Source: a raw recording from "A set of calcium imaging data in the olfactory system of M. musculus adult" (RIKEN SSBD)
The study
The authors use in vivo two-photon GCaMP imaging in adult mice to record sensory neurons, their axon terminals in glomeruli, and mitral/tufted cells, comparing activity during nasal airflow and during odors at several dilutions.

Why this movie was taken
It is one full-field recording of many, with odor anisol 1:100 (dilution inferred from the file name). The mouse is alive and tracheotomized, with artificial sniffing, one cycle per 0.6 s (inferred). GCaMP3 reports calcium in mitral/tufted cells, inferred to be their dendrites in glomeruli. Both panels show the same 509 x 509 µm field, 1.99 µm per pixel. Left: fluorescence in gray, fixed contrast. Right: dF/F against the mean of 48-53 s; black no change, red +30%, yellow +80%, white +150% or more, blue -25%, cyan -50%. 88 frames, 0.429 s apart, cover 39.9-77.3 s of an 81 s recording. Stimulus times are not recorded; onset near 55 s is inferred from other sampled trials, and offset is unknown. Frames are a 3-frame running mean; dF/F is blurred by 4 µm, without detector offset subtraction. There is no motion or bleaching correction. Sniffs cannot be resolved; fast flicker or banding may be aliasing.

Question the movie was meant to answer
Does mitral/tufted cell calcium change around the odor presentation, and if so where, when and in which direction?

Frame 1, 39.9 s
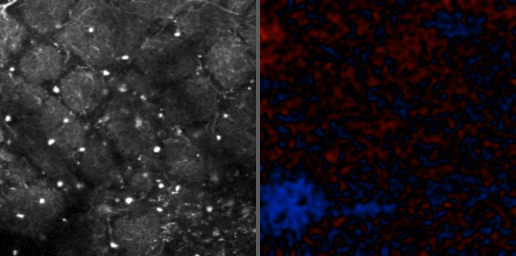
The dendrites of mitral and tufted cells, the output neurons of the olfactory bulb, fill this field. Their tufts are gathered into rounded glomeruli, mostly about 90-130 µm across, some with fine processes coursing through or around them, separated by darker borders where juxtaglomerular cells and glia normally lie. The compact bright bodies between and over the glomeruli could be tufted cell somata or autofluorescent material; resting fluorescence cannot separate these.

From other work, sensory axons expressing one odorant receptor converge on each glomerulus and release glutamate onto these tufts, while local interneurons inhibit both the axon terminals and the dendrites. GCaMP3 therefore reports the net result, and a glomerulus may be excited or suppressed. Airflow alone drives sensory axons in about half of glomeruli in other rodent studies [PMC13116878], so artificial sniffing may drive some glomeruli before any odor arrives. Anisole will test which ones change from that state.

Odor is probably still about 15 s away, and most glomeruli sit within a few percent of their 48-53 s reference. One glomerulus at the lower left is the exception: its calcium signal is about 10% below its reference across its whole width, with a fainter deficit beside it. Its tufts share a common drive, probably airflow or spontaneous sensory input, and this moment may catch that drive in a lull.

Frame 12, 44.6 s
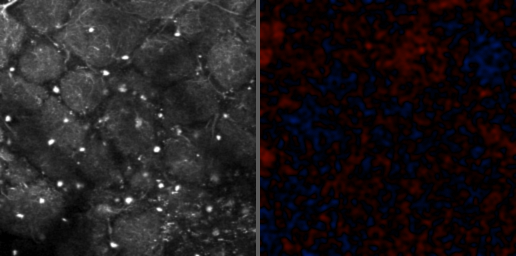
The mitral/tufted dendrites keep fluctuating one glomerulus at a time, well before the inferred odor onset. The lower-left glomerulus regains its reference calcium within about 1 s, then dips by only about 3% at 41.6 and 42.9 s, so its 10% deficit was brief. The repeats could be the sniff rhythm aliased by slow sampling, so they do not establish a slow cellular oscillation.

Meanwhile, the round glomerulus left of center rises by about 8-9% between 41.6 and 42.0 s and is back near reference by 43.8 s. The outer upper-right glomerulus mostly stays slightly below its reference, including now.

Because these changes fill single glomeruli rather than the whole field, they probably reflect shared synaptic drive to sister tufts, from airflow-activated or spontaneously active sensory axons balanced by local inhibition. Small focus shifts could contribute. An odor response must exceed or outlast this variability.

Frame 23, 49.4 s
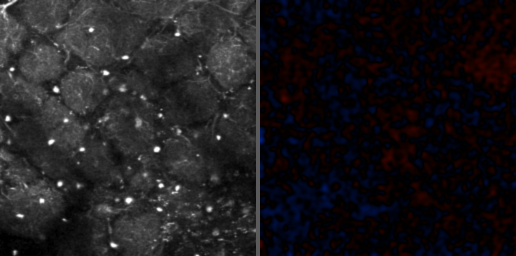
Before the inferred odor onset, the mitral/tufted tufts still fluctuate glomerulus by glomerulus, and one swing is now larger than most. A glomerulus near the top edge, between the inner and outer upper-right ones, falls 4-7% below its reference calcium at 45.5-46.3 s, rises about 12-15% above it at 47.6 s, and is back near reference by 48.5 s. The swing fills a compact, roughly round territory, so sister tufts probably received a shared burst of sensory input after a lull or inhibition. Aliased sniff-locked activity could produce the same reversal.

Other glomeruli do not follow in step. A round one left of center is raised by 5-7% at 46.3 and 47.6 s, while the lower-left one dips faintly at those times and again at 49.4 s. The outer upper-right glomerulus moves from deficit to slight excess, so its earlier low level was not fixed. This independence argues against bleaching or a global brightness change. The quieter map from 48.5 s partly reflects entry into the reference window.

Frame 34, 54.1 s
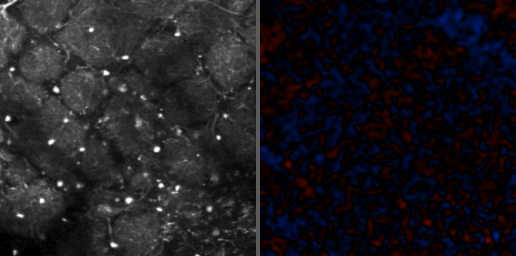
No odor response is evident yet: the mitral/tufted tufts keep up their weak, glomerulus-by-glomerulus fluctuations, now no more than about 5%, to just before the inferred onset. The outer upper-right glomerulus slips from slight excess at 49.4 s to a deficit at 50.2-51.1 s, rises mildly at 52.4 s, then falls below reference again by 54.1 s. Its neighbor at the top edge is slightly low at 51.9-52.4 s and lowest now, about 5% below reference, while the lower-left glomerulus dips barely beyond its usual scatter at 51.9-52.4 s.

Through the whole pre-odor stretch the tufts also share a rhythm of about 1.5 s, the period expected when 0.6 s sniffs are sampled every 0.43 s. Part of this activity is therefore probably airflow-driven and locked to the sniffs, with neighboring glomeruli following different drive or different sniff phases. Lateral inhibition could contribute but is not tested here. The swings to 53 s are centered on zero by the reference itself. The top-edge deficit at 54.1 s lies outside that window, but it resembles this glomerulus's earlier dip, so I read it as ongoing activity rather than odor suppression.

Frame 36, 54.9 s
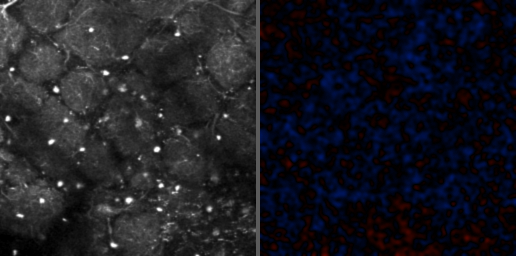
No glomerulus has begun to respond to anisole, even at the inferred odor onset. The bottom-center glomerulus stays about 2% above reference at 54.5 and 54.9 s, less than its own swing of about 6% near 44 s, so this is ongoing activity rather than first sensory drive. Each frame averages its neighbors, so a response starting just after 54.9 s would already begin to show here, and none does.

Elsewhere the tufts drift slightly the other way. The round glomerulus left of center dips by about 5% at 54.5 s and stays faintly low, while the top-edge deficit persists at about 3-4%, still within its earlier range. By 54.9 s a shallow deficit of about 2-4% covers much of the middle of the field, including spaces between glomeruli. That spread could reflect a lull in airflow-driven input or broad inhibition, but a slight focus or brightness change explains it as well.

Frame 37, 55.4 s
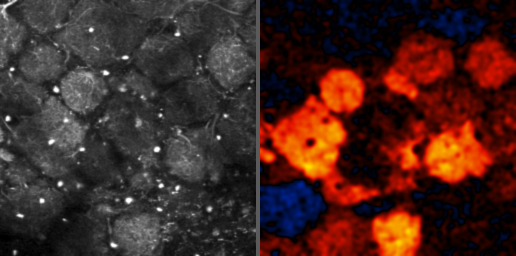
Anisole has almost certainly reached the sensory axons: mitral/tufted tufts in many glomeruli switch on together within one frame step. Calcium rises about 45-60% in the large glomerulus left of center, the round one above it, one right of center and the bottom-center one, and about 20% in two upper-right glomeruli. This far exceeds the earlier swings and stops at glomerular borders, as expected if receptor-specific axons release glutamate onto sister tufts. Because of frame averaging, the true rise is later, steeper and larger than it appears, and most of these tufts probably reach a large part of their response in a single frame.

The central tufts rise only slightly, while the lower-left glomerulus falls by about 8% across its width. Interneurons recruited by the active glomeruli could have cut its ongoing drive, but the fall is no larger than its spontaneous dip at 39.9 s, so it must persist to count as odor suppression. Compact bright bodies show little relative change inside responding glomeruli, favoring autofluorescent material over active somata, though their saturation in the fluorescence view limits this test.

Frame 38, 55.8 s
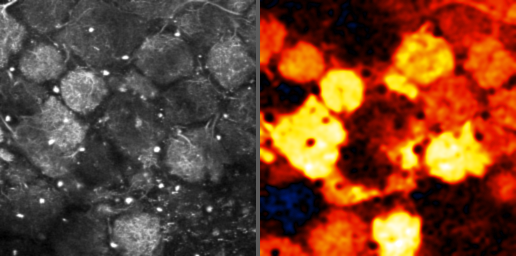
Anisole's effect is both deepening and spreading: the tufts that switched on first now stand about 100-130% above reference, and a second set has joined. The round upper-left glomerulus, near reference at 55.4 s, is up roughly 55%, with rises also at the upper-left edge and in the territory above the right-of-center glomerulus. The inner upper-right glomerulus climbs from about 20% to 70%, overtaking its outer neighbor. Much of this order need not be biological: each frame is scanned from top to bottom, so near onset the uppermost glomeruli are sampled before the odor's effect and appear to join a frame late. The round upper-left glomerulus lies level with upper-right ones that had already responded, so it may truly lag, perhaps by only tens of milliseconds. Slower sensory axons, or weaker ones needing another sniff, could cause that.

The top-edge glomerulus beside the upper-right pair swings from a slight deficit to about 25% above reference, so that dip was not sustained suppression. Diffuse gains between glomeruli may include out-of-focus light. The central tufts respond weakly, reaching nearly 20%, while the lower-left glomerulus is back to about 3% below reference.

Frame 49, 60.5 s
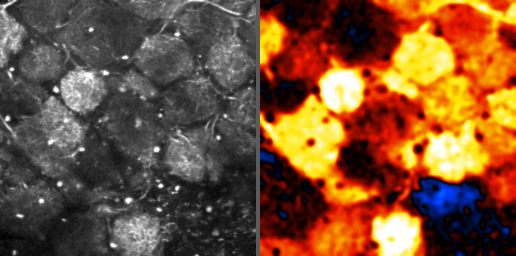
Anisole drives most mitral/tufted tufts to a peak by about 56.7 s, after which the glomeruli part ways. The round upper-left one reaches roughly 100% above reference, then falls to about 20% by 58.0 s. The large one left of center comes close to the 150% display limit or passes it, then declines gradually to about 95%, while the round one above it and the bottom-center one stay near that limit. Such different time courses argue against a shared loss of odor. Receptor adaptation, transmitter depression and local inhibition could each trim some glomeruli sooner, whereas lasting calcium probably reflects continued input.

A dim territory just below the right-of-center glomerulus rises no more than 5% at onset, then drops below reference by 56.7 s and settles about 20% below it from 58.4 s, outlasting the earlier spontaneous dips. Its neighbor's strong excitation makes lateral inhibition possible, but in other mitral/tufted imaging such suppression was nearly always matched by reduced glutamate input [PMC8059884], so lost sensory drive is at least as likely. The lower-left glomerulus passes through reference to a small excess of about 13% at 57.5 s, so its first dip was not odor suppression; if anything, anisole excites it weakly.

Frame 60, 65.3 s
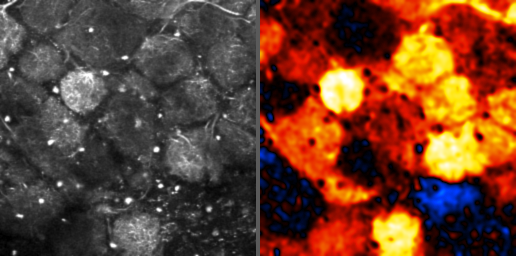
The anisole response is now waning, but each glomerulus loses calcium at its own pace. The tufts of the large glomerulus left of center fall steadily from about 95% to 45% above reference, and the outer upper-right glomerulus drops from roughly 55% to 13%. The bottom-center and inner upper-right ones decline more modestly, while the round one left of center stays very high and the one above the right-of-center glomerulus barely changes, near 70-80%.

That steady one argues against simple odor clearance, after which all tufts should decay together, although uneven afterdischarge remains possible. GCaMP3 usually decays within about a second, so these slow declines probably track waning input or firing, through receptor adaptation, transmitter depression or growing inhibition.

The suppressed territory remains about 22% below reference, some 9 s after it appeared, so its inhibition or lost drive is sustained. The lower-left glomerulus has lost its small excess and is back at reference.

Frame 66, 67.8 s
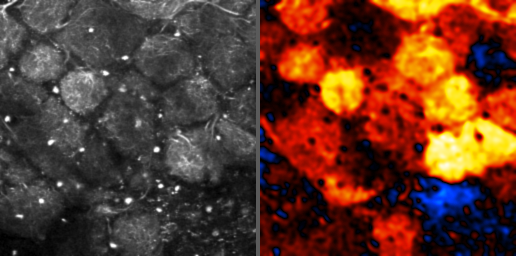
Anisole probably leaves the nose at about 67.4 s: after declining only slowly, the mitral/tufted tufts change abruptly, in both directions. Between 67.0 s and now the bottom-center glomerulus drops from roughly 85% to 30% above reference, the round one left of center from about 120% to 75%, and its large neighbor from about 40% to 25%. The outer upper-right one slips just below reference. This sharp break supports the view that the earlier slow decline was adaptation or inhibition during continued odor, not clearance.

At the same time, the glomerulus at the upper-left corner, the round upper-left one, one at the middle of the top edge and the one beside the right-of-center glomerulus gain calcium. The corner one had stayed within about 11% of reference during odor, so it is responding essentially to odor removal; the others add to an existing response. They may be released from odor-driven inhibition, or regaining airflow drive; field-wide dimming cannot explain opposite changes. The lower-left glomerulus remains close to reference.

The right-of-center glomerulus and the one above it remain high, perhaps through lingering odor or afterdischarge. The suppressed territory stays low, so its inhibition or lost drive has not yet reversed.

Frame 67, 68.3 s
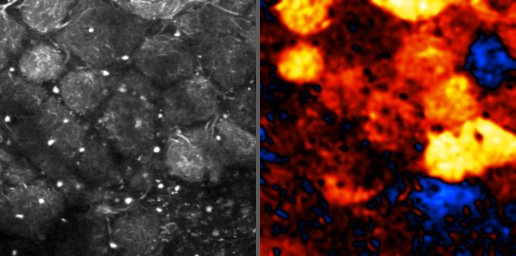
Anisole drive to many tufts is collapsing: the bottom-center glomerulus is almost back at reference, its large neighbor left of center nearly so, and the round one there drops from roughly 75% to 25% above it. Losing this much within about a second fits GCaMP3's own decay after input stops, strengthening the case for odor offset. The right-of-center glomerulus declines only slightly, so its input or firing lingers.

The outer upper-right glomerulus falls on through reference to about 12% below it across its whole width. Adapted axons now responding poorly to airflow could cause this, as could inhibition.

The offset risers keep gaining: the round upper-left glomerulus reaches about 75%, below its brief onset peak, and the upper-left corner one climbs to about 70% after almost no response to the odor. Release from inhibition remains plausible for both. Alternatively, their sensory neurons may be so sensitive that strong odor silences them through depolarization block, known from other work, and they fire only as concentration rises or falls. That fits the round glomerulus better than the corner one, which had no onset burst. The suppressed territory has still not recovered.

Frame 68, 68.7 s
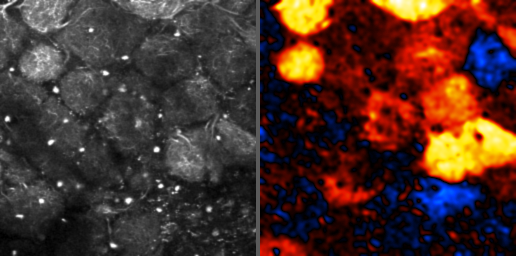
The first-wave tufts have nearly finished switching off: the round glomerulus left of center falls from about 25% to 10% above reference, its large neighbor is at reference, and the bottom-center one is about 3% below it. Input loss plus GCaMP3 decay explains the return to reference. Adapted axons or lingering inhibition could explain the slight undershoot, but it is shallow, so a small brightness or focus change remains possible.

Decay is uneven elsewhere. The inner upper-right glomerulus and the one above the right-of-center glomerulus sink modestly, while the central tufts hold near 17-19%. The right-of-center tufts slip only from about 105% to 93%, so their drive or firing persists over a second after the inferred offset.

The offset risers have nearly leveled off, with the round upper-left glomerulus near 80%, except the upper-left corner one, which still climbs to about 90%. Release from inhibition and recovery from depolarization block both remain possible. The suppressed territory stays low, and the outer upper-right glomerulus sinks to about 15% below reference, so neither has regained its pre-odor activity.

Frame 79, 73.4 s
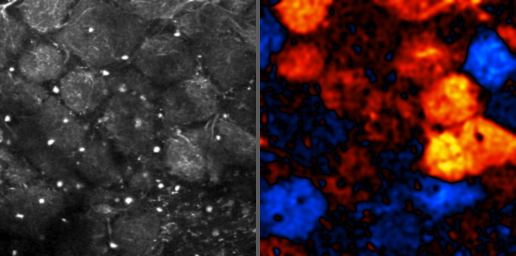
Well after the inferred odor offset, the lower-left glomerulus loses calcium steadily: its mitral/tufted tufts go from reference to about 17% below it, across the whole width and up to a sharp border. Its earlier dips lasted about a second, but this decline builds over more than 4 s, longer than GCaMP3 decay alone explains. The same late fall follows anisole in two other trials of this field, so it is probably an aftereffect of odor. Airflow drive may be weakening or inhibition growing; a uniform focus or brightness shift would not stop at this border.

Meanwhile, the offset risers fade, the round upper-left glomerulus from about 80% to 25% above reference, the mid-top-edge one from about 110% to 25%, and the upper-left corner one from its peak near 100% to under 50%. Their activity was therefore a rebound lasting several seconds, which still fits either release from inhibition or recovery from depolarization block.

The right-of-center glomerulus also declines, but only to about 70%. The one above it regains calcium by about 71 s, so its earlier sag was not final decay. The suppressed territory stays low and the outer upper-right glomerulus deepens to about 25% below reference, so recovery to the pre-odor state takes longer than 6 s.

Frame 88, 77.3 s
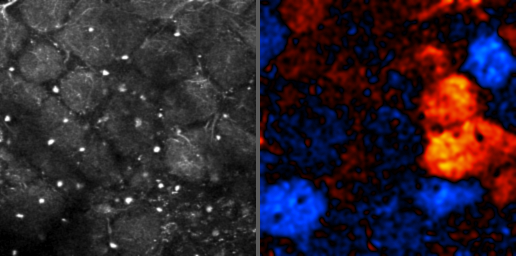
The rebound in the offset risers ends, but not smoothly: the tufts of the round upper-left glomerulus climb from about 25% to 40% above reference at 74.7 s, then fall almost to reference by 77.3 s. That late bump suggests renewed airflow or spontaneous drive on top of a fading rebound. The upper-left corner glomerulus simply declines. The central tufts slip from mildly raised to slightly low, though a small focus or brightness change could add to so shallow a drop.

The right-of-center glomerulus and the one above it still hold about 50% and 40% excess, roughly 10 s after the inferred offset. GCaMP3 decay cannot explain this, so lingering odor at sensitive receptors or persistent firing probably sustains them. The lower-left and outer upper-right glomeruli are 20-25% low, and the suppressed territory, also still about 24% low, has not recovered at all.

Anisole therefore changed mitral/tufted calcium glomerulus by glomerulus, in both directions, with aftereffects outlasting the recording shown. One trial cannot separate inhibition from altered sensory input.

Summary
Each glomerulus gathers axons from sensory neurons sharing one receptor onto mitral/tufted dendrites, and GCaMP3 reports the net effect of that excitation and local inhibition. Before odor (39.9-54.9 s), single glomeruli fluctuated by up to about 12%, usually for about a second, with a shared 1.5 s rhythm that fits aliased sniffs, so airflow probably drives part of it. At 55.4 s many glomeruli rose together, and others appeared by 55.8 s, partly because each frame is scanned from top to bottom. Several passed 100% above reference, while a territory below the right-of-center glomerulus fell below reference by 56.7 s and settled about 20% low. The round upper-left glomerulus peaked briefly, whereas others stayed high or declined slowly, suggesting glomerulus-specific adaptation or inhibition. Near 67.4 s, the probable odor offset, many excited tufts lost calcium within about a second as others rebounded, peaking at 68.7-69.1 s; the upper-left corner glomerulus, almost silent during odor, reached nearly 100%. The rebounds had largely faded by 77.3 s, but two right-side glomeruli remained 40-50% high and three territories remained 20-25% low, so the network had not returned to its earlier state.

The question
Yes: mitral/tufted calcium changes around the odor presentation, clearly in this trial. Excitation dominates, starting at 55.4 s in glomeruli left of center, right of center, at bottom center and upper right; 60.5 s shows its extent and the one sustained suppressed territory. Central tufts respond weakly. At 67.4-68.3 s many excited glomeruli collapse, the upper-left and mid-top-edge ones and the one beside the right-of-center glomerulus rise, and the outer upper-right one falls below reference. The 54.9 s frame shows how small the earlier fluctuations were. Two other anisole trials of this field repeat the same excited, suppressed and offset-responding glomeruli at nearly the same times, so the pattern is tied to the stimulus rather than to chance. Anisole as the cause is still only partly established: stimulus times are inferred, and no airflow-only control is available. The movie cannot separate inhibition from altered sensory drive.

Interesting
1. The round upper-left glomerulus responds near onset, to about 100%, and again after probable offset, to about 80%, while its neighbor at the upper-left corner barely responds to odor and then rises to nearly 100%. This could mean release from inhibition or sensory neurons escaping depolarization block; the corner glomerulus, lacking an onset burst, fits block less well. The pattern is clear and recurs in the other trials, the mechanism uncertain. Image their axon terminals across dilutions, and repeat with local GABA receptor blockade.

2. The right-of-center glomerulus and the one above it stay 40-50% high about 10 s after probable offset. Lingering odor at sensitive receptors or persistent firing could sustain them. I am confident of the excess, not its source. Record odor concentration and axon terminals together, and stop airflow after offset.

3. The outer upper-right glomerulus passes from excitation to a deficit that deepens over several seconds to 20-25% and lasts to the end; the lower-left one, only weakly excited by odor, sinks as far. Adapted axons may no longer follow airflow, or inhibition may persist. I am confident of both deficits and, since they recur in the other trials, fairly confident that they follow odor. Compare repeated odor and airflow-only trials, then stimulate the axons optogenetically during the deficit.

